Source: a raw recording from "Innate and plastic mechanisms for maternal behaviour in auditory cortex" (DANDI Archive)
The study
Mouse pups away from the nest emit ultrasonic distress calls, and virgin females can learn to retrieve them while co-housed with a mother and litter. The authors imaged calcium in excitatory or inhibitory auditory cortex neurons of female mice during pure tones, recorded pup calls, and calls morphed to be faster or slower, to ask how much sensitivity to pup calls is innate and how experience and oxytocin shape it.

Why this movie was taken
It samples a pup-experienced (co-housed) virgin female, mouse EV38 (C57BL/6), left auditory cortex in vivo. Two-photon imaging of a calcium indicator (type not recorded) in excitatory neurons; a cell brightens as calcium rises with firing. Pup calls with changed inter-syllable intervals were played; sound times are not stored, so brightening cannot be matched to a sound. The session label contains call codes 61f and 71b, listed in the metadata as prototypes; what its other numbers mean is unsure. One grey panel, 232 frames, 0 to 59.14 s (about 3.9 frames/s), from raw frames 41-274 of 820. Running mean of 3 frames (0.8 s), 0.9 px smoothing, fixed contrast, gamma 0.85, enlarged 1.5-fold; no motion or bleaching correction. Scale not recorded; the view may be rotated or mirrored. The excerpt was not chosen for its content and may be uneventful.

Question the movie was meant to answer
Which excitatory neurons, if any, change in brightness while morphed pup calls are played, when, and how does activity differ between cells?

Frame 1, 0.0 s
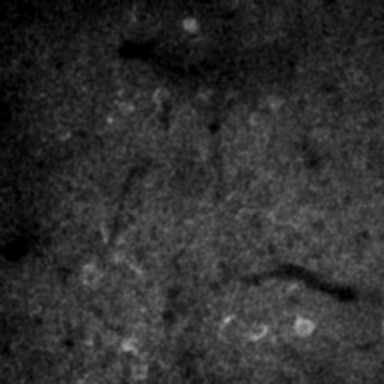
Excitatory neurons of the auditory cortex sit here in a dense felt of their own dendrites and axons, fed by blood vessels. Sound reaches them through thalamic and local cortical synapses. When a neuron fires, calcium enters through voltage-gated channels and binds the indicator, and brightness climbs within a fraction of a second, then falls more slowly as pumps clear the calcium. In auditory cortex generally, inhibition keeps such responses sparse and brief. Pup calls carry a rhythm of repeated syllables, so changing the intervals tests which timings these cells accept in a female that has lived with pups.

At the start, most of the population appears quiet. A few somata stand out, several as rings with dark centres, as expected when the indicator is kept out of the nucleus. One compact cell at the far edge is filled throughout, perhaps because indicator has entered its nucleus or because the plane cuts it differently. A single frame cannot separate recent firing from high indicator expression. The diffuse glow between somata comes from neuropil, probably with out-of-focus cells, while the dark branching strips and spots are most likely vessels, whose blood plasma and cells carry no indicator.

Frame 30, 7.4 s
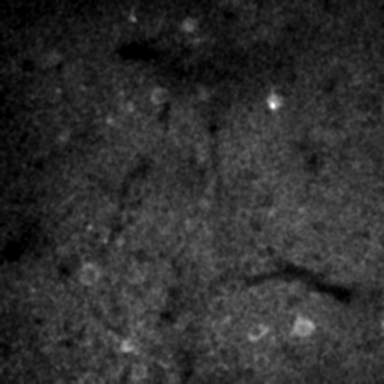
One excitatory neuron has just fired, probably in a short burst. Its soma was barely above the neuropil until 6.1 s, peaked near 7.0 s and is still among the brightest in the field, so calcium rose within about 0.8 s. The signal is strongest on one side of the soma, and a thin process, probably a dendrite, leaves the opposite side.

It did not act quite alone. Between 6.1 and 6.9 s a punctum, a neurite near the filled cell and a dim soma elsewhere brighten with it, more briefly, and a compact cell near the opposite edge is in its second bout. That cell first brightens at 2.6-3.6 s, fades by 4.9 s, brightens again at 6.1 s and dims by 7.4 s, which suggests two bouts of firing with calcium clearance between them. With the first bout only, a short curved neurite and a chain of fragments beyond it light up together and are gone by 4.9 s. They may belong to that cell or share its input; the tissue holds still here, so a focus shift is a poor explanation. Several ring-shaped neurons hold nearly steady, so their brightness is more likely baseline indicator than new firing.

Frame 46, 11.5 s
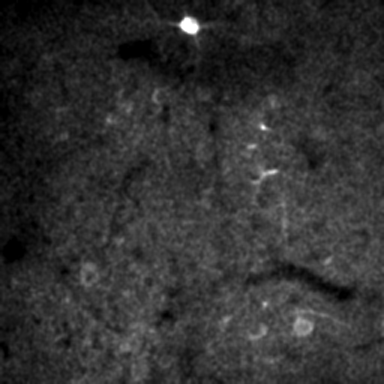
The evenly filled cell beside the vessel at the field edge, visible at rest until now, has begun to fire strongly. Its soma stays at its resting brightness through 10.2 s, is clearly brighter at 10.8 s and saturates by 11.0 s; thin processes, probably dendrites, then light up around it. That suggests repeated spikes adding calcium faster than pumps remove it, with calcium also rising in the dendrites. A darker patch shows inside the soma as it rises, so its nucleus may be only partly filled with indicator. The neuron that fired earlier held a plateau until about 9.2 s and has since lost most of its signal, consistent with some further spikes and then clearance. Several scattered puncta flash briefly at 8.2-9.2 s.

Separate neurites also become active: one short piece from 10.5 s, then several, including a forked one from 11.3 s. They are probably dendrites crossing the plane, filled with calcium by back-propagating spikes or local dendritic events. Their parent soma is not visible; they could belong to one cell or several. Overlap with the firing soma hints at shared input. The vessels hold still, so a focus shift is unlikely to have revealed them. Most other somata stay quiet, so activity remains sparse.

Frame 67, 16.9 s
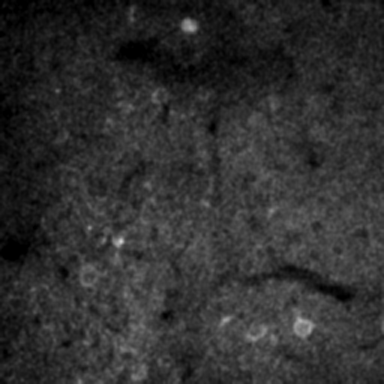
The filled edge cell is recovering from its burst, and its calcium clears over several seconds. Its saturated core shrinks from 11.8 s and is gone by 13.8 s; the signal halves about 2.6 s after its peak, or somewhat faster given the clipping, and at 16.9 s still stands nearly twice as far above the neuropil as at rest. Its thin processes have already faded by about 12.5 s. Thin dendrites have more membrane per volume, so pumps there probably empty them sooner; in visual cortex pyramidal cells, too, somatic calcium signals rise and decay more slowly than dendritic ones [PMC6974354].

The separate neurites were not fully in step. Most pieces fade by 12.3 s, when the forked one is near its brightest; it drops sharply by 13.3 s and is nearly gone at 14.3 s. Nearby ring-shaped neurons stay visible throughout, which favours real calcium transients over a focus shift. Different parent cells, or branches clearing at different rates, could explain the mismatch.

New activity is small: a lone punctum at 13.3 s, then a dim ring-shaped soma, touching the site of the first short neurite, that brightens only between about 15.4 and 16.4 s. A compact spot with a faint process, perhaps a dendrite, lights up at 16.9 s near a steady ring-shaped neuron. Most somata remain quiet.

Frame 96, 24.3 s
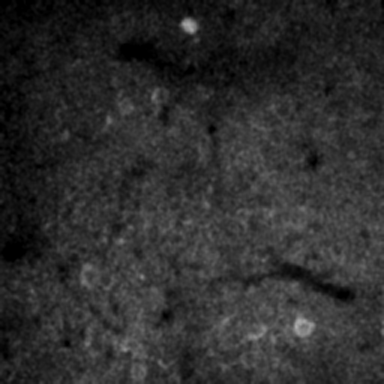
A brief, shared burst of calcium ran through several fine processes, then the network returned to sparse firing. The compact spot seen at 16.9 s has already faded by 18.2 s. Between 19.2 and 20.0 s, several small puncta, an elongated neurite and a chain of fragments near one field edge light up, with two more puncta farther away. Most are gone by 20.5 s, though one punctum persists until then. These are probably dendrites crossing the plane. Their near-synchrony could reflect shared input or one unseen parent cell, although the distant puncta make a single parent less likely. A soma cut by the same field edge brightens in two steps, near 19.5 and 21.0 s, so at least one cell body took part.

Later events are separate: a lone punctum near a dark vessel peaks at 23.0 s, while the filled edge cell, by now almost back to rest, starts its second bout at 21.8 s, peaks near 22.5 s and has partly dimmed at 24.3 s. It reaches well below its earlier ceiling, which fits fewer spikes than at 11.5 s.

The ring-shaped neurons show no clear transients; faint outlines that come and go beside them may reflect slight focus shifts.

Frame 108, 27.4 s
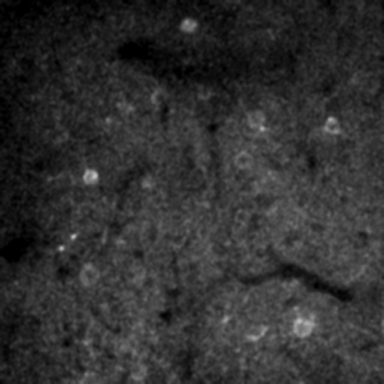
Several excitatory neurons have become active within about 1.5 s, the broadest rise in somatic activity so far, after a quiet stretch to 25.9 s. By 26.4 s a bright punctum, a dim ring-shaped soma touching it, a second ring nearby and a compact soma beside a vessel have appeared. A triangular neuron with faint processes follows at 26.9 s and strengthens by 27.4 s, when another soma goes from a faint outline to bright and two puncta light up near it.

The punctum lies where the first short neurite lit at 10.5 s, and the ring touching it brightened near 16 s without it. It is already dimming while that soma stays faint, so it is probably a dendrite or bouton with its own calcium transient. The staggered onsets suggest recruitment by shared input, perhaps a call or a spontaneous cortical up-state, with each cell reaching threshold at its own time.

Vessel outlines also change slightly, so a focus shift may have exposed the dim rings; it explains less well the staggered, bright signals. The evenly filled edge cell is still clearing its calcium, with only a slight upturn near 26.9 s, so it takes little part in this group.

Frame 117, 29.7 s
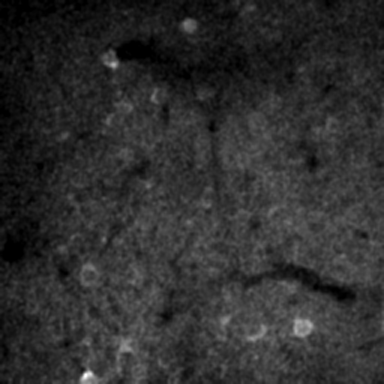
The wave of activity passes from cell to cell rather than holding the same neurons active. As the first members go quiet, others take over. The soma and two puncta that lit up last collapse together between 27.6 and 28.2 s. In the same interval a ring-shaped neuron and a separate punctum brighten, then both fade by 28.7 s. The triangular neuron peaks near 28.2 s and has lost most of its signal by 29.7 s. A neuron against the large vessel starts faintly at 28.2 s, peaks around 29.2 s and is now dimming, while another, cut by the field edge, climbs from 28.4 s, peaks near 29.4 s and is still bright.

The spread of onsets over some 3 s looks more like successive inputs, perhaps call syllables, or rolling spontaneous activity than one synchronous volley; inhibition may help keep each bout short. The collapse at 27.6-28.2 s is much faster than the clearance seen in the filled edge cell, so a focus shift may have contributed, although the triangular neuron brightened meanwhile. The compact cell near the opposite edge, which fired twice in the first 7 s, begins to brighten again at 29.7 s, more weakly and with short processes showing.

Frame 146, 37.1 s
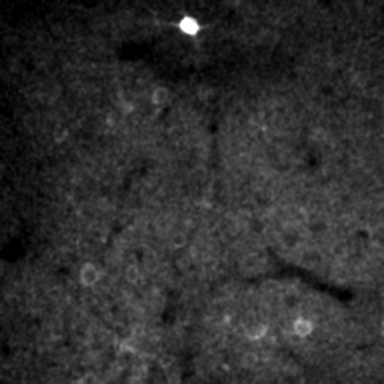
The filled edge cell has fired a third burst, at least as strong as the one at 11.5 s. Its soma is near baseline at 34.6 s, brighter at 35.8 s and saturated from 36.4 s, and thin processes appear on both sides. These are probably its dendrites, loaded by back-propagating spikes. A cell that repeatedly fires hard and recovers is unlikely to be damaged and calcium-overloaded. Other work links nucleus-filled indicator to weaker, abnormal responses [PMC9699699], but this cell shows a darker patch inside as it rises.

The earlier wave has ended: the neuron against the large vessel is quiet by 31.0 s, and the edge-cut neuron is dim then and mostly gone by 32.3 s. The triangular neuron has a smaller second bout, peaking near 31.2 s. The compact cell near the opposite edge fades by 31.0 s, fires strongly at 33.3-33.8 s, then dims over 2-3 s.

At 35.1-35.8 s several scattered neurite fragments light up together, including the curved neurite seen at 2.8 s, and are gone by 37.1 s. This time the compact cell is not firing, so the curved neurite probably has another parent or its own input. The ring-shaped neurons stay steady, so a focus shift explains these transients poorly.

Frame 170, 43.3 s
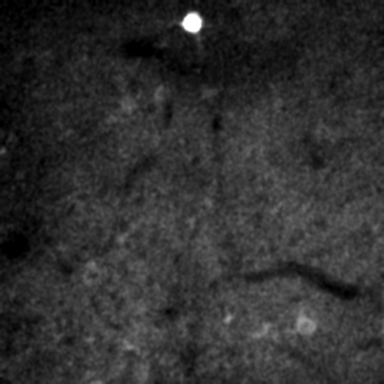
The filled edge cell fires in two bouts: its calcium falls after the burst at 37 s, reaching a clear low at 40.2-40.5 s, then saturates again by 41.0 s with fine processes relit. Its further swelling at 43.3 s is less certain as firing, because vessel outlines and several rings change together there, indicating that the tissue or focal plane moved.

Other cells contribute only brief neurite signals. At 38.1 s the curved neurite, the chain of fragments beyond it, a punctum and a branch near the field edge light up together, and most fade by 39.2 s, while a long, straight process appears for about a second around 38.7-39.2 s. The curved neurite and the chain flared together at 2.8 s too, so they are probably parts of one axon or dendrite, or are driven by one source. The compact cell fired with them then but is silent now, so it is probably not their parent. The punctum is the one that flashed at 10.5 and 26.4 s. The curved neurite relights at 40.2 s, while the edge cell is at its dimmest, so the two are probably driven separately. By 41.2 s these neurites are quiet, and the ring-shaped neurons show no clear firing.

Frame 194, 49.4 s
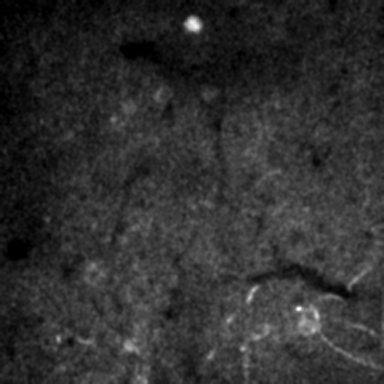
A set of neurites around the ring-shaped neuron below the vessel lights up twice, in the same layout. A bright punctum, a curved piece beside the ring, long processes toward the field edge and fragments farther away appear at 44.8-45.3 s, are gone by 46.3 s and return, several brighter, at 49.4 s. Repeated spiking in one or a few neurons, or repeated shared input to their dendrites, could cause this. The ring's soma barely brightens, so it is not clearly their parent. However, the tissue moves a little at both times, and the vessel and ring change shape at 49.4 s, so a focus shift may contribute to both appearances.

Between these episodes, separate puncta near the opposite edge appear at 47.1-48.4 s and are gone by 49.4 s, probably neurites crossing the plane with their own timing. The compact cell near that edge, active several times before, brightens again over roughly the same period, more weakly than at 33.5 s.

The filled edge cell has been clearing its calcium since about 45.5 s: its saturated core shrinks steadily and is gone by 49.4 s. This slow fall suggests that firing tapers off while pumps empty a heavy load, though tissue movement could steepen the last second.

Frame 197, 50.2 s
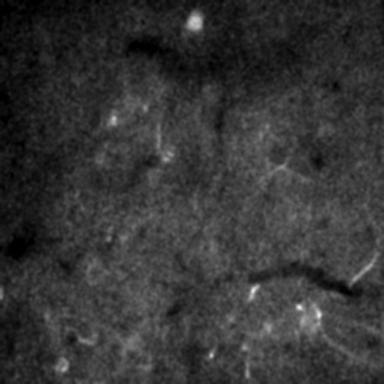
The brain is moving, bringing a slightly different depth of cortex into focus, so most of what is new here need not be firing. The drift starts around 49 s, when the field begins to slide and the ring below the vessel changes outline, and its largest step comes between 49.9 and 50.2 s. The upper vessel and the edge cell then shift, several rings fade, and a new ring-shaped soma appears near the bottom edge. At mid-depth of the field, where the forked neurite lit at 11.5 s, a branch point with several arms emerges, probably the same dendrite cut at another level. A straight process ending beside a bright spot appears from 49.9 s next to a changing vessel, so new calcium there is uncertain.

One punctum brightens by 49.7 s, before the largest step but already during the drift, so it is only a fair candidate for activity. The neurites around the ring below the vessel stay lit, but they appeared as the drift began, so depth as well as calcium may explain them; their long processes fade as the tissue moves, so that loss may not be clearance.

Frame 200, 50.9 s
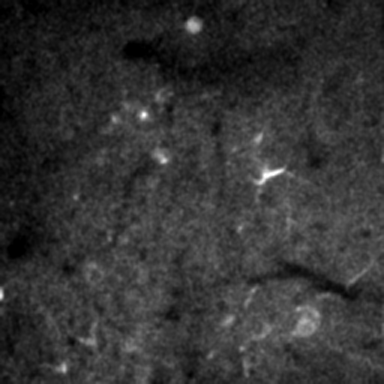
The cortex is still moving through the focal plane, and one branched dendrite at mid-depth of the field becomes far brighter. It was a faint branch point at 50.2 s, thicker at 50.4 s, and is saturated along its main arm by 50.9 s. Its arms now have nearly the same forked shape as the neurite that lit at 11.5-12.3 s, so this is very probably the same dendrite. Then the tissue was still and the branch rose and fell on its own, which shows that it can carry a real calcium transient. Calcium entry, through back-propagating spikes or a local dendritic event, therefore probably contributes now. A short piece nearby brightens in step, perhaps another branch of the same neuron. However, the arms also change shape, so a thicker part of the dendrite may have come into focus; frame averaging would make even an abrupt shift look gradual.

Several other changes fit movement better. The vessel below thins and the neuron beneath it now shows a clear ring, suggesting a cut through its nucleus, while the surrounding bright neurites fade. The bottom-edge ring shrinks to a spot, and the straight process disappears. A punctum in the upper group brightens steadily, but its cause is equally uncertain.

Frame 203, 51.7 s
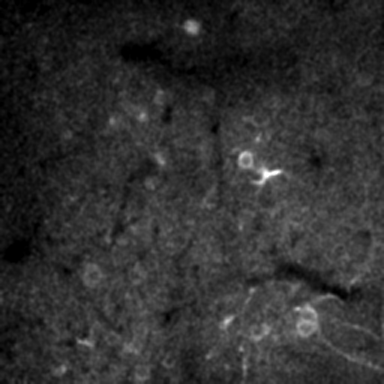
The tissue is still shifting in depth, and a ring-shaped neuron beside the branched dendrite comes into view. Its cytoplasm is absent at 51.2 s, visible at 51.5 s and brighter at 51.7 s around a dark nucleus. Because small vessels and other faint somata sharpen over the same interval, the shift probably exposed this cell; firing may add to its brightness but cannot be separated out. It could be the dendrite's parent, though no clear connection shows.

The branched dendrite stays saturated as its arms change shape, so its high signal survives some change of plane, which makes a sustained calcium load more likely.

Below the vessel, the long processes running from the ring toward the field edge return by 51.5 s, in the layout seen at 49.4 s. Their earlier loss was therefore probably mostly movement, though renewed spiking is possible. The soma now looks like two adjoining loops, perhaps two neighbouring cells. The bright punctum in the upper group fades as the plane changes, so clearance is uncertain.

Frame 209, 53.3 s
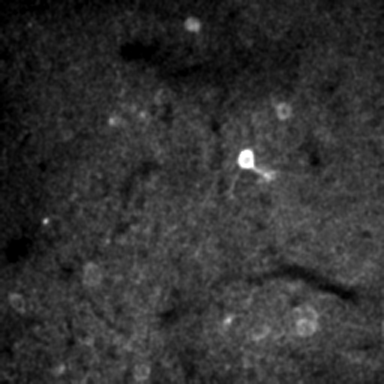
The ring-shaped neuron is now firing hard, and it is very probably the parent of the branched dendrite. I saw no connection at 51.7 s, but a process joining the soma to the branch point emerges by 52.2 s and is clear from 52.5 s. Another thin process, probably a second dendrite, leaves the soma's base. The soma is fairly steady until 52.2 s, then climbs to near saturation by 53.3 s. Its outline changes little, so accumulating spike-driven calcium explains the rise better than focus alone.

The dendrite was saturated before its soma, perhaps because calcium rises faster in thin branches or entered locally. Its arms now shorten and dim, probably partly as they leave the plane.

The tissue still moves: the long processes below the vessel vanish by 52.7 s, and two rings appear abruptly at 53.3 s, so neither change is clear activity. A punctum near the edge vessel rises from 52.0 s, peaks around 52.5-52.7 s and fades, possibly a brief neurite transient.

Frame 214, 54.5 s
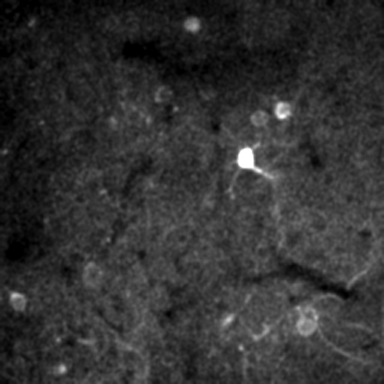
The ring-shaped neuron keeps a heavy calcium load, probably from continued spiking, while tissue movement reveals more of its dendritic tree. Its soma stays saturated, so further increases cannot be read. The dark nuclear spot is still visible at 54.0 s and lost by 54.3 s, probably because the plane now cuts away from the nucleus or the surrounding glare covers it. A third process, probably another dendrite, emerges from the top of the soma from 53.8 s, and the main dendrite loses its fan-like end to become a longer, straighter shaft.

A neighbouring ring-shaped neuron is a likely second responder: it brightens steadily from 53.3 to 53.8 s with little change in outline, then stays bright. The soma near the opposite edge brightens only after 54.0 s, but its shape also changes, so firing is less certain there.

The long processes below the vessel return from 53.8 s as other neurites and a faint soma appear, which again favours depth shift over renewed spiking.

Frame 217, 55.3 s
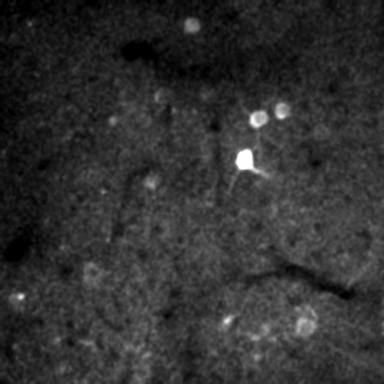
A third neuron in this small cluster has probably started firing. The ring-shaped soma between the saturated neuron and the second responder was only modestly above the neuropil at 54.5 s. It brightens in each frame to 55.3 s while keeping its size, dark nucleus and position, so calcium is probably rising in its cytoplasm. Thin processes, probably dendrites, appear on opposite sides of it by 55.3 s. The lower one passes close to the saturated neuron, but this does not show a synapse between them.

The second responder dims over the same 0.8 s, and its dark centre becomes less distinct. That could be calcium clearance, a different cut through the cell, or both. The three neurons have thus become bright in turn. The compact soma beside a vessel, farther off, also rises from about 54.5 s. Dim rings at the positions of the first and third neurons, and this compact soma, all appeared together at 26.4 s, so shared input or local recurrent excitation may link them, though a depth shift could expose them together.

Tissue movement continues: the long processes below the vessel fade, the saturated neuron's upper process disappears, and the soma near the opposite edge shrinks to a bright spot on a dim body. None of these is clear evidence of silencing.

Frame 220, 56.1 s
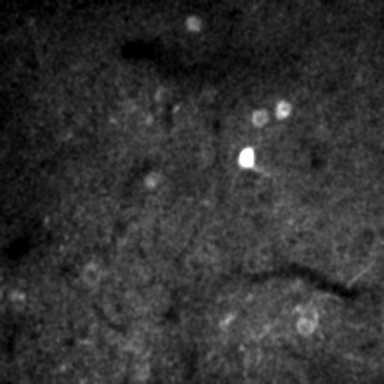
The third neuron's bout was brief: its calcium signal falls in every frame from 55.3 s, and by 56.1 s the soma is again only a modest ring around its nucleus. Its thin processes are already faint at 55.6 s and lost soon after, matching the earlier order of dendrites emptying before somata. The soma keeps roughly its size and outline, so calcium clearance after a few spikes probably contributes, but the fall is faster than the several-second decays seen before, and leaving the best focal depth may add to it.

The second responder meanwhile brightens again, unevenly, as its dark centre becomes distinct. That fits a new cut through its nucleus at least as well as renewed firing, so its earlier dimming was weak evidence of clearance.

The first neuron's soma stays saturated, so its decay cannot be read. Its dendrites dim, through clearance or movement out of plane. A straight process emerging beside the lower vessel again suggests a depth shift.

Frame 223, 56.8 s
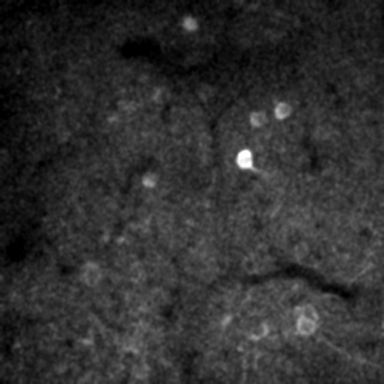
The first neuron has probably begun to clear its calcium. Its soma stays saturated through 56.6 s, but by 56.8 s slightly dimmer patches show inside it, so the signal has just dropped into readable range after more than 3 s at the ceiling. The basal dendrite is still attached, but its outer part is fading. This would fit slower firing with pumps catching up, although a cut nearer the nucleus could also dim the interior.

Its two neighbours decline as well. The third neuron fades further to a patchy ring, while the second responder dims as its dark nucleus widens, so for that cell a new plane explains the change as well as clearance does.

The cortex is still moving: somata shift slightly together, a branching vessel emerges near the first neuron, and the straight process beside the lower vessel fades after 56.6 s. The long processes from the ring below that vessel return from 56.3 s, in their familiar layout, so this is weak evidence of new spikes.

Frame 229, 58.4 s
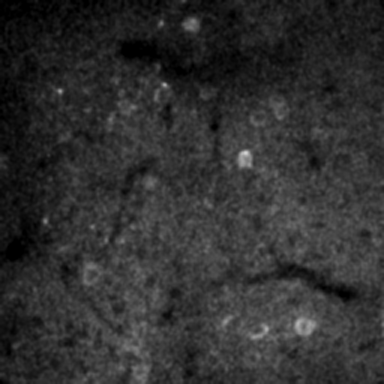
The first neuron is now clearly clearing its calcium, which supports the start of decay I suspected at 56.8 s. Its soma falls in nearly every frame from 57.1 s to a patchy, moderately bright body at 58.4 s, about 1.5 s after leaving saturation. The basal dendrite fades alongside it and is lost by about 58.1 s. Pumps probably now outpace calcium entry as firing slows or stops, but the soma also becomes flat-based where the dendrite left it, so the plane is moving off that junction and exaggerates the drop.

Its two neighbours sink to faint rings with dark nuclei, close to the neuropil. The cluster's activity thus seems to be ending, though depth shift contributes: vessels sharpen, another ring emerges near the upper vessel, and the double loop below the lower vessel becomes one ring as its long processes vanish.

A punctum near the field edge appears at 57.1 s, peaks around 57.6 s and is faint by 58.4 s, perhaps a brief neurite transient.

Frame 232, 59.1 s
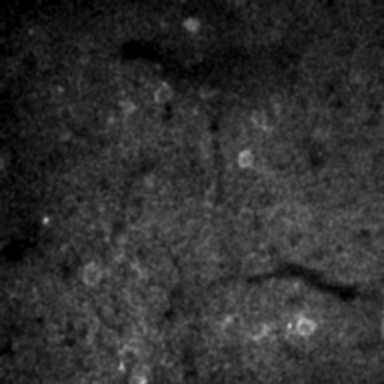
The first neuron continues to clear its calcium as the excerpt ends. Its soma dims in each frame from 58.4 s, and by 59.1 s its cytoplasm again forms a modest ring around a darker centre, probably the nucleus. Its flat base rounds off over the same interval, so the plane is still moving through the cell and the true clearance rate cannot be read.

The second responder breaks into faint fragments, while the third neuron's ring opens. Because the vessel beside them lengthens and a curved vessel farther away fades, a new cut explains these changes better than firing. The small bright spot that appears at the third neuron's base is less clear: it lies where a punctum flashed near 10.8, 26.4 and 38.1 s, so the same neurite may be active again or merely back in focus. Two other puncta, one beside the bright ring below the lower vessel and one near the bottom edge, appear by 58.6 s and persist, so they could be active neurites or newly exposed ones.

Overall, a few excitatory neurons fired strong, staggered bouts while most stayed quiet; without sound times, call selectivity remains unknown.

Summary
Excitatory auditory cortex neurons receive sound-related input from the thalamus and local cortex. Spikes admit calcium, the indicator brightens, and pumps then restore baseline over seconds. In awake rat auditory cortex, sounds typically drive under 5% of neurons strongly at any instant [PMC2214813], and here too most of the population stayed quiet. One neuron fired near 7 s. The filled cell at the field edge fired hard at 11.5 s with its dendrites lit, more weakly at 22.5 s, hard again from 36.4 s, and once more from 41.0 s, then cleared slowly from about 45.5 s. A compact cell near the opposite edge also fired repeatedly (about 3, 6 and 33.5 s, weakly at 30 and 48 s). Several cells rose in a staggered sequence from 26.4 to 29.7 s. Neurites below the vessel lit up at 45.3 s and 49.4 s, both with some movement. From about 49 s the cortex moved in depth, making brightness harder to interpret. Even so, one ring-shaped neuron almost certainly fired strongly: its probable dendrite was saturated by 50.9 s and its soma near saturation by 53.3 s, before clearing from about 56.8 s. At 59.1 s the vessels again resemble those at 0.0 s, yet this soma remains well above its early level, suggesting residual calcium.

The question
The movie answers this partly. It shows that activity is sparse and differs between cells: a single bout (7 s), repeated bouts in the edge cell (11.5, 22.5 and 36.4-49 s) and the compact cell, a staggered group (26.4-29.7 s), and a sustained response in one neuron (53.0-56.6 s) while its neighbour's bout lasted about a second (54.5-56.1 s). Steady ring-shaped neurons mostly show baseline indicator. Transients before 43 s are the most secure, apart from slight shifts around 26-29 s; movement weakens many from 49 s. Because sound times are missing, the movie cannot show whether any cell responded to a call, preferred an interval or fired spontaneously. In a pure-tone recording from this mouse that shows the same vessels, the same edge cell also fires strong bouts, so its firing is not specific to pup calls.

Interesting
1. The forked dendrite lit up at 11.5-12.3 s with no brightening where its probable parent soma later appeared, and was saturated (50.9 s) before that soma (53.3 s). This could mean local dendritic spikes, or simply a soma out of plane at first, faster filling of thin branches or a shift in depth. Low confidence: in visual cortex layer 5 cells only 1.4% of apical tuft events lacked a somatic one [PMC6974354], which favours the simpler readings, although this dendrite may be of another type. Fast volumetric imaging of soma and dendrite, with a static second-colour marker, would test it.

2. Three neighbouring neurons brightened in turn (53.3-55.3 s), followed by a compact soma farther off. Two of the three, and that compact soma, also appeared together at 26.4 s, so they may form a co-active group with shared input or recurrent connections. Low to moderate confidence, since depth shift could reveal them both times. Repeated motion-corrected trials would test co-activity; holographic stimulation of one cell would test coupling.

3. Strong activity in the last 10 s coincided with brain movement. Arousal or locomotion might raise excitability, or movement might merely expose bright cells; axial shifts of a few micrometres alter the brightness of small structures such as boutons in particular [PMC7318612]. Low confidence from one episode; pupil and running records, with sound-free trials, would separate these.

